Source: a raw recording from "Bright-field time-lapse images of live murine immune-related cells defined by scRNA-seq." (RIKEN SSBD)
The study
The depositors filmed single live mouse cells without labels, then isolated each with an automated cell picker and assigned its type by single-cell RNA sequencing. One set covers three cell lines (T cell, leukemia, hematopoietic progenitor); the other covers primary CD4+ T, CD8+ T and B cells from blood.

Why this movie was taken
It is one of many recordings in a collection pairing bright-field movies with sequencing-defined cell types; it was not chosen for any event. The target is one cell of the T cell line, probably imaged in a mixture of the three lines (inferred from the file name). Any other cell in view is of unknown type. No treatment or control is recorded; medium, temperature and substrate are unknown. Greyscale transmitted light, 20x objective, one focal plane; brightness is optical contrast and depends on focus, not a reporter. 30 frames, 1 min apart, 0 to 29 min. The field is 32 x 32 µm, enlarged 4x from 100 x 100 pixels (0.08 µm per pixel as shown), so fine detail is limited. The crop appears to be re-centred on the cell in each frame, so travel across the dish cannot be read and neighbours may shift because the crop moves.

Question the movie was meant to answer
What do the shape, outline, internal texture and any contacts of this cell look like over 29 min, and do they change?

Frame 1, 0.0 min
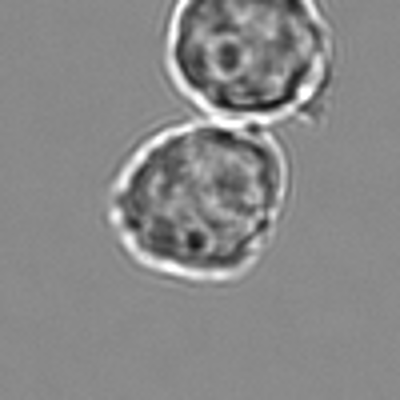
The target is a single living mouse cell of a T cell line, later identified by its RNA. Lymphoid lines like this usually grow as near-spherical cells in suspension, with a large nucleus and a thin rim of cytoplasm holding mitochondria, vesicles and sometimes lipid droplets. A contractile actomyosin cortex under the membrane rounds the cell up; where actin pushes outward or membrane-cortex attachment gives way, the cell makes protrusions or blebs. The recording asks how far this resting architecture, and any contact, changes over 29 minutes without a known stimulus.

At the start the cell looks intact: its border is continuous and its interior richly textured, with no sign of swelling or fragmentation. At about 13 to 14 µm across it is large for a resting lymphocyte but reasonable for a proliferating line. It is not perfectly round; it bulges to a blunt corner on one flank and is flattened or slightly notched on the other, so cortical tension is probably uneven. A compact granule about 1.5 µm wide, perhaps a lipid droplet or vesicle, lies near the margin away from the neighbour. The nuclear boundary cannot be drawn confidently. The target touches a rounder cell of unknown type along a short border, which could be adhesion, recent division or chance settling.

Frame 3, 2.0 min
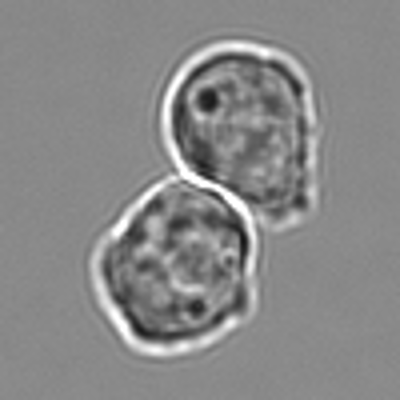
Both cells are actively reshaping, and the partner changes most. Over two minutes it goes from nearly round to polarised: a ruffled patch on its margin beside the contact becomes a bulge by 1 min, then a broad, blunt lobe reaching along the target's flank, while its outer side straightens. Growth over a minute or two fits actin-driven protrusion, perhaps helped by cortical pressure. A simple bleb is less likely because the lobe looks textured and the whole cell lengthens with it.

The shared border lengthens and curves, with the target bulging into its partner, so the two surfaces yield to each other. This fits weak adhesion, but pressing alone could do it, and no synapse can be inferred. The target's cortex is also dynamic: its blunt corner smooths by 1 min, then new angles form elsewhere. Its granule stays near the pole away from the contact. The crop is now centred on the pair, so displacement in the field does not show migration.

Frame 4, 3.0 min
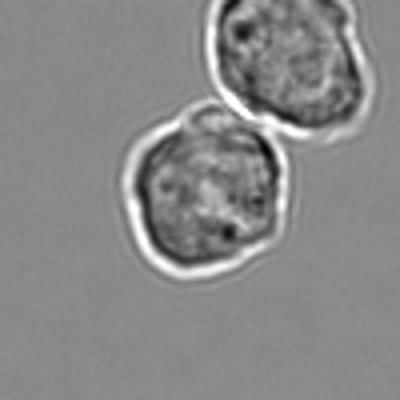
The target now makes its own protrusion: within a minute a shallow dome, about 4 to 5 µm wide and under 2 µm high, rises beside the contact, where its margin was smooth at 2 min. The dome is pale and finely outlined, and the granular cytoplasm stops near its base. That suggests a bleb, in which pressure drives organelle-poor fluid under membrane that has come loose from the cortex, or where the cortex has weakened. A thin actin-driven ruffle remains possible; in other cells, blebs usually retract within a minute or two as actomyosin reassembles beneath them.

The partner's narrow lobe has filled out into a broad, rounded end that no longer wraps the target's flank, and its straight outer side is now indented. The shared border is shorter, so the close fit at 2 min was transient, arguing against a firm, spreading adhesion. The cells still touch. The target's rim remains continuous elsewhere, and its granule stays at the pole away from the partner, so nothing suggests injury.

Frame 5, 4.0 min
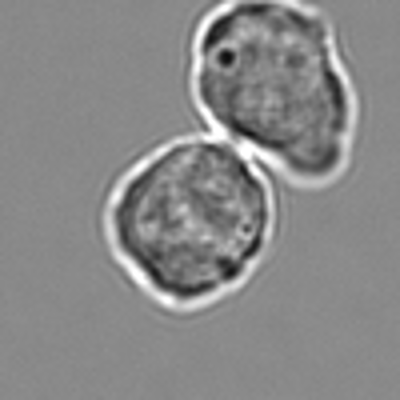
The target's dome has lasted no more than about two minutes: the margin beside the contact is smooth again, with a continuous dark rim. This short life supports a bleb, with actomyosin probably rebuilding under the loose membrane, though a collapsed ruffle would look similar. Simple retraction may not be the whole story. Granular cytoplasm now reaches that margin, and the main body is slightly longer toward it, so cytoplasm may have partly filled the dome. The rest of the cortex keeps reshaping, with a straighter flank and a new blunt corner. The large granule now lies against the rim at the far pole.

The partner has narrowed again into a blunt lobe about 5 µm wide that extends past the contact, and its outer side remains indented. A cleft separates this lobe from the target, and the cells touch only along a short border. The partner's repeated reshaping therefore looks largely independent of a spreading adhesion.

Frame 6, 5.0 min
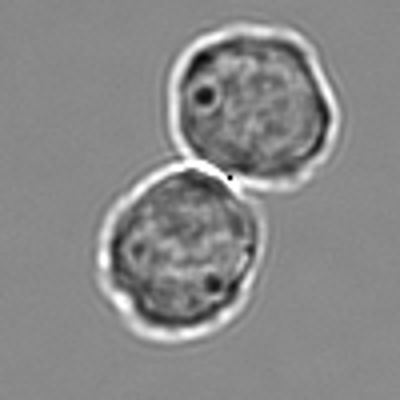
The partner has pulled in its lobe and rounded up within a minute. The blunt extension beyond the contact is gone and its end is now broadly curved, leaving only a shallow dent and corner on its outer side. Its actomyosin cortex has probably drawn the lobe back as the actin supporting it disassembled. This makes the lobe an exploratory, reversible protrusion rather than sustained polarisation. The contact survives the retraction and is slightly longer, so weak adhesion is plausible, but simple crowding still fits. The small black spot there is probably pixel overflow, not a vesicle.

The target keeps its overall size but is reshaped at the side away from the partner: a notch now sets off a rounded bulge at the far pole, consistent with uneven cortical tension. Its large granule stands clear of the rim, about 1 µm inward, while a smaller one now abuts the rim. Intracellular transport or slight cell rolling could explain both shifts.

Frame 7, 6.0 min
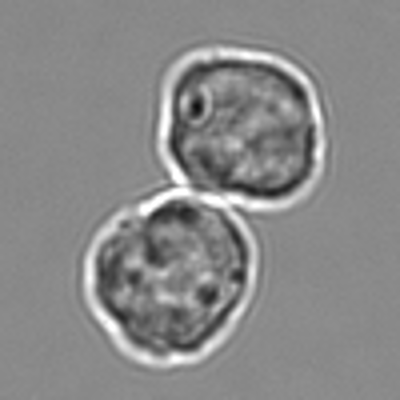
Both cortices keep relaxing and re-forming their local dents without a lasting change of axis. In the target, the notch beside the far pole has largely smoothed out and the pole tapers more, while a low shoulder with a pale, finely outlined edge stands beside the contact. This is probably a new weak spot in the cortex, a small bleb or ruffle, but a small granule already lies just inside its margin, so it is not a clear, organelle-free bleb.

The target's large granule has moved about 1 µm closer to the smaller granule at the rim, which has barely shifted within the cell. That favours movement through the cytoplasm over rigid rolling, although tilting out of the focal plane could contribute.

The partner's outer dent has flattened, and it has not re-extended its lobe, supporting full retraction. It now tapers into the contact, which persists but is slightly shorter; adhesion that is weak or merely incidental still fits.

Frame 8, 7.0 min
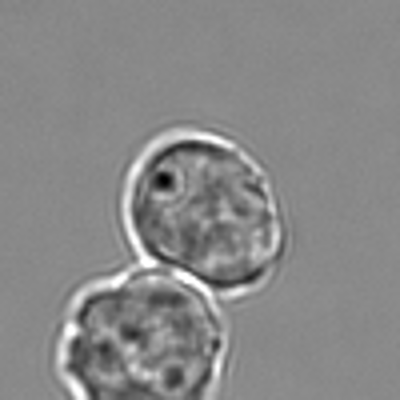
The partner has rounded its boxy outline into an oval and lost its taper into the contact, probably because cortical tension evened out around most of its edge. One outer flank is the exception: it is flattened and its rim is broken by a small wrinkled patch, perhaps a ruffle or folded membrane. The shared border is longer again, and the target's convex margin now presses into the partner's flattened side. The contact is persistent but compliant, which fits weak adhesion or simple pressing.

On that margin, the target carries a pale, finely outlined cap with darker cytoplasm set back behind it. A shallow bleb is likely, although a focus shift could mimic part of it. Its outer flank has become more angular. The large granule has reversed direction, now about 4 µm from the rim granule, so its approach was not sustained.

The crop is now centred on the partner and cuts off the target's far pole, so the assignment of "target" in these notes is uncertain.

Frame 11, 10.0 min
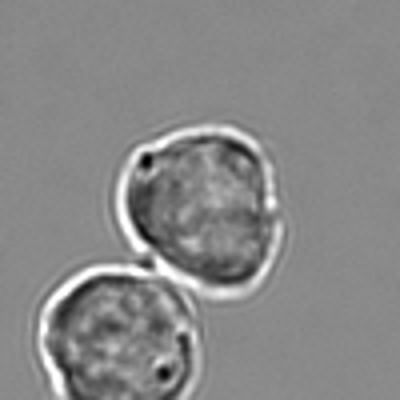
Both cells keep remodelling their cortex while the junction between them gives and then partly peels apart. The shared border keeps its length at 8 min, when the partner's flank drapes over the target, then shortens by roughly a third by 9 min and stays short. A wedge opens at one end as both surfaces there become rounder. Cortical tension apparently exceeds any adhesion, again arguing against a spreading contact.

The target absorbs most of its pale cap: the shoulder beside it smooths by 8 min, and by 10 min granular cytoplasm and a dark rim occupy most of that margin, consistent with bleb retraction. Its "rim granule" becomes a streak 2 to 3 µm long beneath the flank, so it may be a membrane fold or the edge of a small bleb rather than a vesicle. Sharpening of the large granule probably reflects focus.

The partner turns angular, with wrinkling on its outer flank peaking around 8 min. Its own dense granule approaches the rim in steps over about two minutes, covering a little over 1 µm between 7 and 9 min, and ends in a corner of the margin. Transport or cell deformation could do this; no release is visible.

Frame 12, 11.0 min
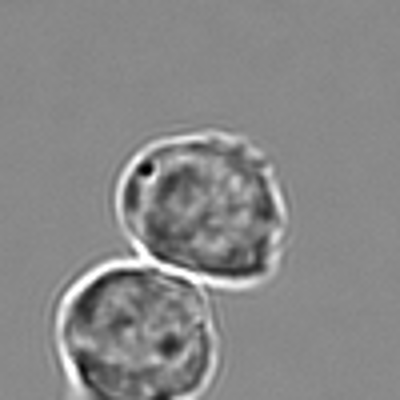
The two cells press back together, reversing much of the peeling seen by 10 min. The wedge at one end of the junction has narrowed almost to a point, and the shared border lengthens from about 4 to 5 µm as the target's facing margin lies flatter along its partner. Closure within a minute shows the contact is adjustable; weak adhesion or crowding could drive it.

The partner's outer flank, smooth along most of its length at 10 min, is now wrinkled in two patches away from the contact, probably from renewed ruffling or small blebs. Its granule corner has rounded out and the granule sits slightly inside the margin, so it was not being expelled. A pale zone near that rim could be a shallow bleb, though focus may contribute.

In the target, the streak under the flank has faded, favouring a transient fold or focal change. A blurred dark body now lies farther inward, perhaps the large granule tilted out of focus, but its identity is uncertain.

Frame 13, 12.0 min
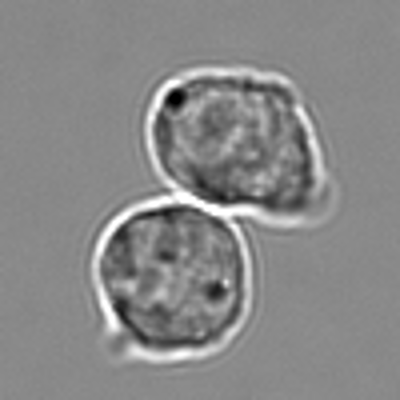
The partner has pushed out a new protrusion at its blunt corner beyond the contact, while the target has become rounder. In the partner, a pale, finely outlined cap about 4 µm wide stands up to 2 µm beyond the granular cytoplasm, where the margin was wrinkled a minute ago. Its organelle-poor look and speed suggest a bleb at a locally weakened cortex, although a thin actin ruffle would look similar. The body tapers toward it and the margin beside the contact turns concave, so cortical tension is uneven. The other wrinkled patch has smoothed.

In the target, the pale strip on its outer flank is replaced by a smooth, continuous dark rim, consistent with the cortex re-forming under loose membrane. At its far pole, now back in view, a small pale projection or tuft interrupts the edge; a trace was already visible at 11 min. The blurred body has sharpened, supporting the idea that it is the large granule coming back into focus.

The contact persists, only slightly shorter.

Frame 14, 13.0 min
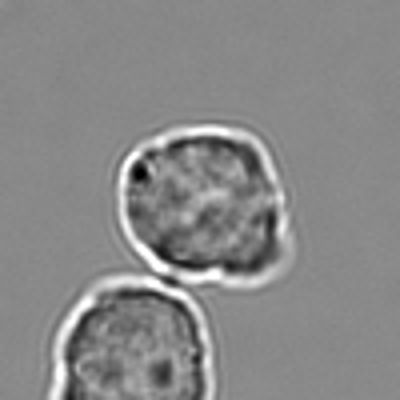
The two cells have come apart, or nearly so, within a minute. The shared border has become two separate margins, with a dark sliver about 0.5 µm wide between them. The sliver is darker than open medium, so it probably marks a narrow gap through overlapping optical fringes and its width is not the true spacing. Both surfaces curve smoothly there with no drawn-out point, so any adhesion was probably weak enough for cortical rounding or slight body movement to break it. A thin tether could still link them below this resolution.

The partner is also drawing back its protrusion. The pale cap is narrower and stands only about 1 to 1.5 µm out, dark granular cytoplasm has filled in behind it, and the body is rounder. This fits bleb retraction as actomyosin re-forms beneath the membrane. A small notch marks the cap's base on the side facing the target, and the partner's dense granule stays at the opposite pole.

The target develops a waist on its outer flank, suggesting local contraction or uneven tension. Its large granule keeps its place but blurs, probably through focus. The crop hides its far pole, so the tuft cannot be followed.

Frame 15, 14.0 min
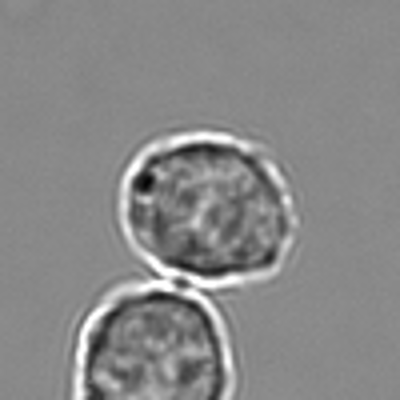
The partner finishes absorbing its protrusion. The pale cap and the notch at its base are gone, leaving a blunt corner with granular cytoplasm close beneath a narrow rim. The cap stood for one to three minutes. That is long beside the roughly 50-second blebs of mouse killer T cells short of Arp3 (PMC7028084), but within the one to two minutes of retraction described for blebs generally (PMC4632591), so its lifetime alone cannot separate a bleb from a folding ruffle. The neighbouring flank, away from the contact, now bulges outward with a thin, beaded edge, so cortical weakness or ruffling has probably shifted there. Its dense granule stays near the margin at the opposite side, showing no release.

The target's end facing the partner becomes a smoother dome and the waist on its visible outer flank evens out, as expected if local contraction relaxes. Its large granule keeps roughly its place but blurs further, probably by tilting out of focus.

The separation seen a minute ago now looks less certain: the dark sliver has shrunk to a spot with the bright margins meeting on both sides, so the cells are touching at a point or nearly so.

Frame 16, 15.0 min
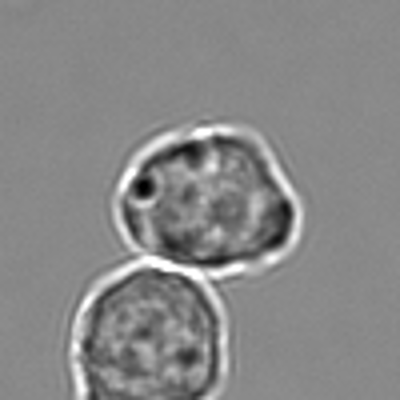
The two cells have pressed back together, so the parting at 13 min was brief or incomplete. The dark spot between them is gone, and the margins now merge along about 4 to 5 µm. The target's domed end has flattened against its partner, leaving a corner where the contact begins. Rejoining within a minute fits weak adhesion or a surviving tether, but shape change and crowding alone could do it.

The partner draws in the flank that was bulging with a beaded edge. That side is now smooth and slightly concave, and the cell narrows to a blunt pole, where dark cytoplasm lies close under the rim. Local contraction probably flattened the flank and pushed cytoplasm toward the pole. A new dark patch under its opposite margin may be a fold. Its granule keeps its place but looks rounder, with a pale ring, as a refractile droplet or vesicle would when focus shifts.

The target's outer flank kinks inward again, suggesting its waist has returned.

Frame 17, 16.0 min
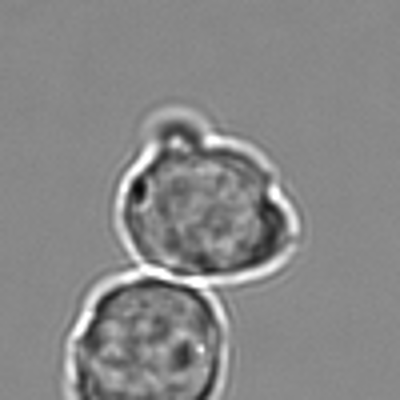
The partner pushes out a new protrusion on the side away from the contact, near its dense granule. Within a minute a rounded knob about 3 to 4 µm wide and 2 µm high breaks through a rim that was continuous, close to the dark patch I suggested was a fold. That patch has gone, so it may have marked the weakening cortex or stored membrane. The speed and rounded shape favour a pressure-driven bleb, but the knob is blurred, probably lying outside the focal plane, and a ruffle remains possible.

On the opposite flank, the partner's shallow concavity sharpens into a notch that sets off the blunt pole, still filled with dark cytoplasm. A local band of contraction could both pinch this flank and raise pressure for the bleb, but cause and effect cannot be shown. The granule now looks flattened against the rim, without visible release.

The contact persists at about 5 µm, and the target's outer flank keeps its kink.

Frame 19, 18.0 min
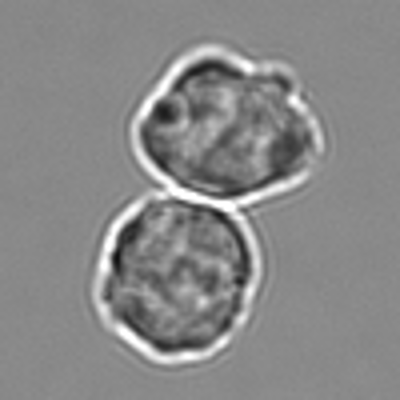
The partner is turning its knob into part of the cell body while a new weak spot opens beside it. At 17 min the knob is sharper and darker inside, and by 18 min it has merged into a broad dome with a continuous rim. If it is a bleb, cytoplasm has flowed in as cortex rebuilt beneath the membrane, so it is absorbed by filling and widening more than by collapse. However, it has now lasted at least two minutes, longer than the roughly 50-second blebs measured in Arp3-depleted mouse killer T cells (PMC7028084), so an actin-supported pseudopod is about as likely.

The opposite notch disappears by 17 min, straightening that flank and drawing the cell into a triangle, which suggests that local contraction relaxed. A minute later a faintly outlined bump about 3 µm wide rises from the same flank, probably another bleb or ruffle, so the surface stays unstable after the notch goes. The granule rounds up and moves slightly inward, again without release.

The contact shortens briefly, then returns to about 5 µm. The target, now fully in view, remains intact and about 13 to 14 µm across; its flank kink has eased and its far-pole tuft is gone, so both were temporary. Its large granule can no longer be identified confidently.

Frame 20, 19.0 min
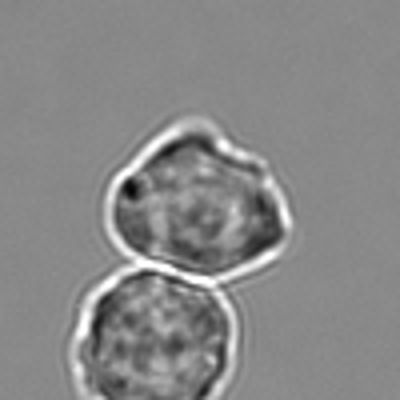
The partner takes back its newest bump within about a minute. Where the bump stood, the flank is now nearly flat, with a beaded edge over a continuous dark band, as expected if cortex re-formed beneath loose, folded membrane; a collapsing ruffle could look the same. The neighbouring dome also narrows into a blunt peak, and dark cytoplasm fills a sharper corner at the pole beyond the contact. The cell is therefore more angular but no smaller in outline, so contraction is probably redistributing its contents. Its granule is again against the rim, darker and more compact, partly through focus, with no sign of release.

The contact lengthens slightly, from about 5 to 6 µm, as the target's small shoulder beside it smooths into the border. Weak adhesion or pressing still suffices. On its outer flank, the target shows a grey strip between a dark inner edge and the pale outline, probably a shallow bleb, though tilt could contribute. Its far pole is cropped out.

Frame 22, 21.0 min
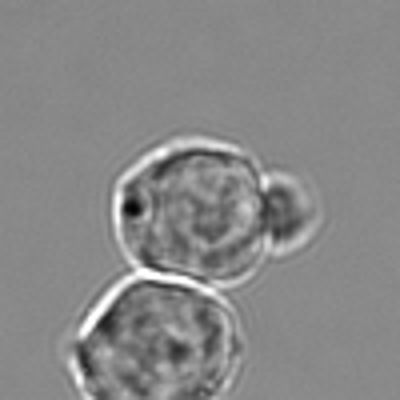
The partner makes its largest, most bleb-like protrusion so far at the dark-filled pole beyond the contact. At 20 min a thin, pale bubble about 5 µm across stands there, as expected when pressure drives fluid under membrane freed from the cortex. By 21 min the pole carries a knob nearly 7 µm wide and 4.5 µm tall, dark inside and pinched at a neck. This may be the same bleb after cytoplasm flowed in. It may also be a second bleb, since in Arp3-depleted mouse killer T cells a bleb grows and retracts in about 50 seconds (PMC7028084). The body has rounded to about 12 µm and lost its peak, as if contraction pushed contents across. A dark line across the neck may be the old cortex. An out-of-plane particle settling there is less likely, because the body shrinks as the knob appears. The granule and the protrusion shift the same way around the cell, by about 15 to 20 degrees, so the cell may also have rotated slightly.

The contact stays at least 6 µm long. The target loses its grey strip by 20 min, then straightens that flank to a sharp corner. A double edge with a small speck beside the contact suggests a new shallow bleb.

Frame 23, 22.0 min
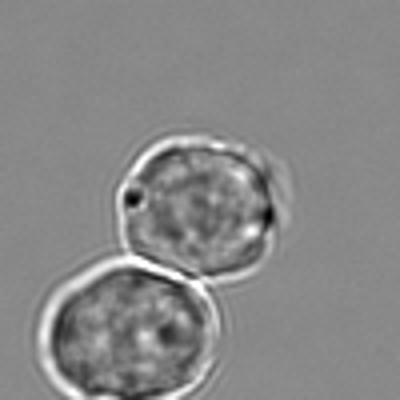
The dark-filled knob has left the partner's focal plane within a minute. A faint veil about 1.5 µm deep now lies outside a nearly continuous dark rim. Actomyosin probably rebuilt beneath the loose membrane and pulled the knob in, returning cytoplasm to the body, which is slightly wider at 12 to 12.5 µm. The veil could be leftover membrane, a thin ruffle, a new bleb just starting, or the knob tilted mostly out of focus; one image per minute cannot choose between these. No detached fragment is visible, so shedding lacks support. A dense spot at the former neck may be bunched membrane or cortex. The partner's granule stays near the opposite rim, with no visible release.

The target also relaxes: its sharp outer corner and interrupted rim become a smooth curve with only a shallow dent, so uneven tension there has mostly evened out. The edge beside the contact is still faintly double, but its speck is gone. The cells keep a contact of about 5 to 6 µm, so the loss of the knob barely affects it.

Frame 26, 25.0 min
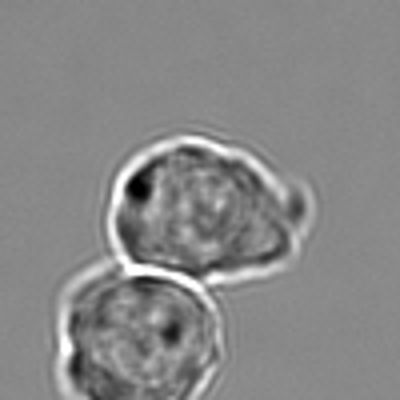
The partner keeps protruding at the same stretch of cortex, with probable blebs there appearing and vanishing within about a minute. At 23 min two dark-filled knobs, together about 10 µm along the rim, stand up to 4 µm out; by 24 min they are gone except for a faint trace. Then the body itself stretches toward that side, from about 12 to 15 µm, ending in a blunt pole with a new 2 µm knob beside it. Cytoplasm has probably been pushed into the weakened region, though actin-driven extension is possible. At one image per minute, a fresh bleb cannot be told from one that moves in and out of focus. No free fragments appear, and the granule stays near the opposite rim, first flattened and then larger, partly through focus.

The target squares off at 23 min, then holds an outer-flank notch at 24 and 25 min, suggesting local contraction. Its dark internal body persists, probably the large granule. The contact shortens at 24 min, then recovers to about 6.5 µm with the target doming into its partner.

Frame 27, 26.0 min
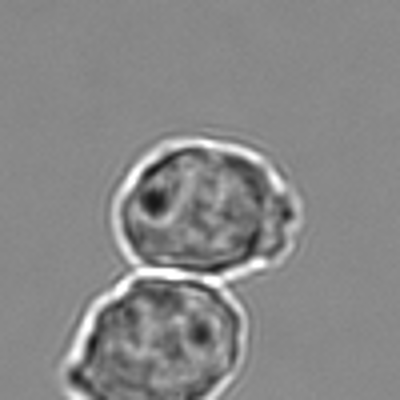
The partner is pulling its contents back from the weak pole. The granular body, stretched to about 15 µm a minute ago, has rounded to roughly 11 to 12 µm behind a new dark, curved boundary. Beyond that boundary it leaves a pale cap about 6 µm wide and 2 to 3 µm deep, with a beaded edge. An actomyosin cortex has probably re-formed across the base of the pole, squeezing granules inward and leaving loose, organelle-poor membrane outside. A fresh bleb or thin ruffle could look similar. The 2 µm knob has shrunk to a dark spot on the cap's edge, with no detached fragment. The granule now sits clear of the rim with a pale ring, through slight transport or focus.

The target's outer flank straightens obliquely, and its notch gives way to a small dark-tipped corner, perhaps a bleb or fold. Its dome into the partner has flattened, while the contact remains about 6.5 µm long, suggesting the two cells' tensions are now more balanced there.

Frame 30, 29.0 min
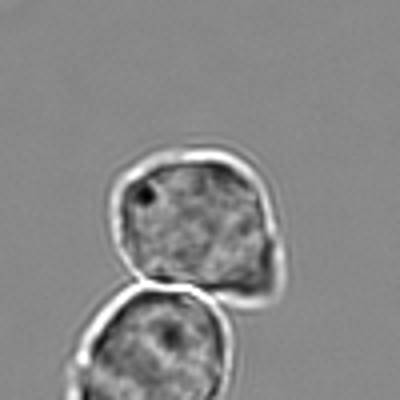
The partner re-inflates the pole it had just walled off, which supports repeated local weakening of the cortex there. Its pale cap first crumples by 27 min into a wrinkled patch about 3 µm wide, as expected for loose membrane being drawn in. By 28 min the dark boundary is interrupted beside this patch, and granular cytoplasm extends through the gap into a short, pointed protrusion. By 29 min this has filled into a broad, blunt corner overhanging the contact, with a smooth rim. Pressure-driven flow into weakened cortex is likely, though actin may have pushed the point outward. The partner's granule shifts about 0.5 µm back toward the rim and looks more compact, without release.

The target rounds up near the contact and domes into its partner, but a pale, broken edge on its outer flank suggests another bleb. Its dark body holds its place, about 3.5 µm from the contact, so there is no sign that it is being drawn toward the partner. The border shortens slightly, to about 6 µm. Both cells end intact in the visible parts, still remodelling, with no clear synapse.

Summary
Two living cells keep a roughly stable size while their surfaces remodel continually. In rounded lymphoid cells, contractile actomyosin under the membrane holds pressure in; local weakening lets blebs form, and rebuilt cortex retracts or fills them. The movie fits this cycle, although actin ruffles or pseudopods could explain some protrusions and no molecule was labelled. In one study of mouse killer T cells, blebs appeared only after Arp3 depletion and lasted about 50 seconds (PMC7028084). At one image per minute, successive shapes may therefore be different blebs.

The cell first called the target makes small, brief protrusions (clearest at 3 and 6–7 min) and temporary notches. Its partner extends and retracts a lobe (1–5 min), then makes repeated pale or dark-filled protrusions at 12–13, 16–18, 20–21, 23 and 25–29 min. The largest single knob, nearly 7 µm wide at 21 min, is no longer visible at 22 min. The dark filling suggests that cytoplasm enters some protrusions.

The contact yields, shortens and nearly or briefly breaks at 13 min, rejoins by 15 min, and is about 6 µm long at the end. Both cells appear intact in their visible parts.

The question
The movie answers this partly. Both cells have continuous or briefly interrupted rims, textured interiors and distinct granules. Their outlines change within a minute, from rounded to angular, waisted or blebbed (compare 6, 13, 19, 21 and 29 min). Internal texture changes too, but focus and tilt confound much of that, and no nuclear boundary is clear. The contact changes reversibly (2, 10, 13, 15, 25 min), without evidence of a synapse.

The main limit is identity: the crop starts on one cell, but from 7 min is centred on its partner, except at 12 and 18 min, when it takes in the pair. I cannot say which was sequenced as the T cell line, so the more active cell may be the true target. Three other recordings of this line show similarly sized, granular cells with low, reversible bulges, which does not settle the choice.

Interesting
1. The partner protrudes repeatedly at one pole (2–4, 12, 20–29 min), each time about 160 to 180 degrees from its dense granule, even as both shift around the cell. This suggests a persistent weak patch or a polarity axis. The protrusions at 16 and 18 min are exceptions, and rotation in depth is unseen. Faster 3D imaging of membrane, F-actin and myosin, with blebbistatin and inhibition of ezrin or Arp2/3, would separate blebs from ruffles.

2. The granule keeps to that opposite side from the first minutes, nears the rim at 7–9 min, and steps about 1 µm inward at 26 min. In migrating T cells, endo-lysosomes gather at the rear (PMC13503823), so it could mark a rear pole; a droplet simply lodged there is also possible. Its position is fairly certain, its identity is not. Lipid, lysosome and microtubule dyes would test this.

3. The contact re-forms after near-separation and ends longer than at 9–10 min. Weak adhesion, a surviving tether, recent division or crowding could explain this; my confidence in any one is low. Earlier lineage tracking, membrane-labelled 3D imaging, integrin blockade and gentle flow would distinguish them.

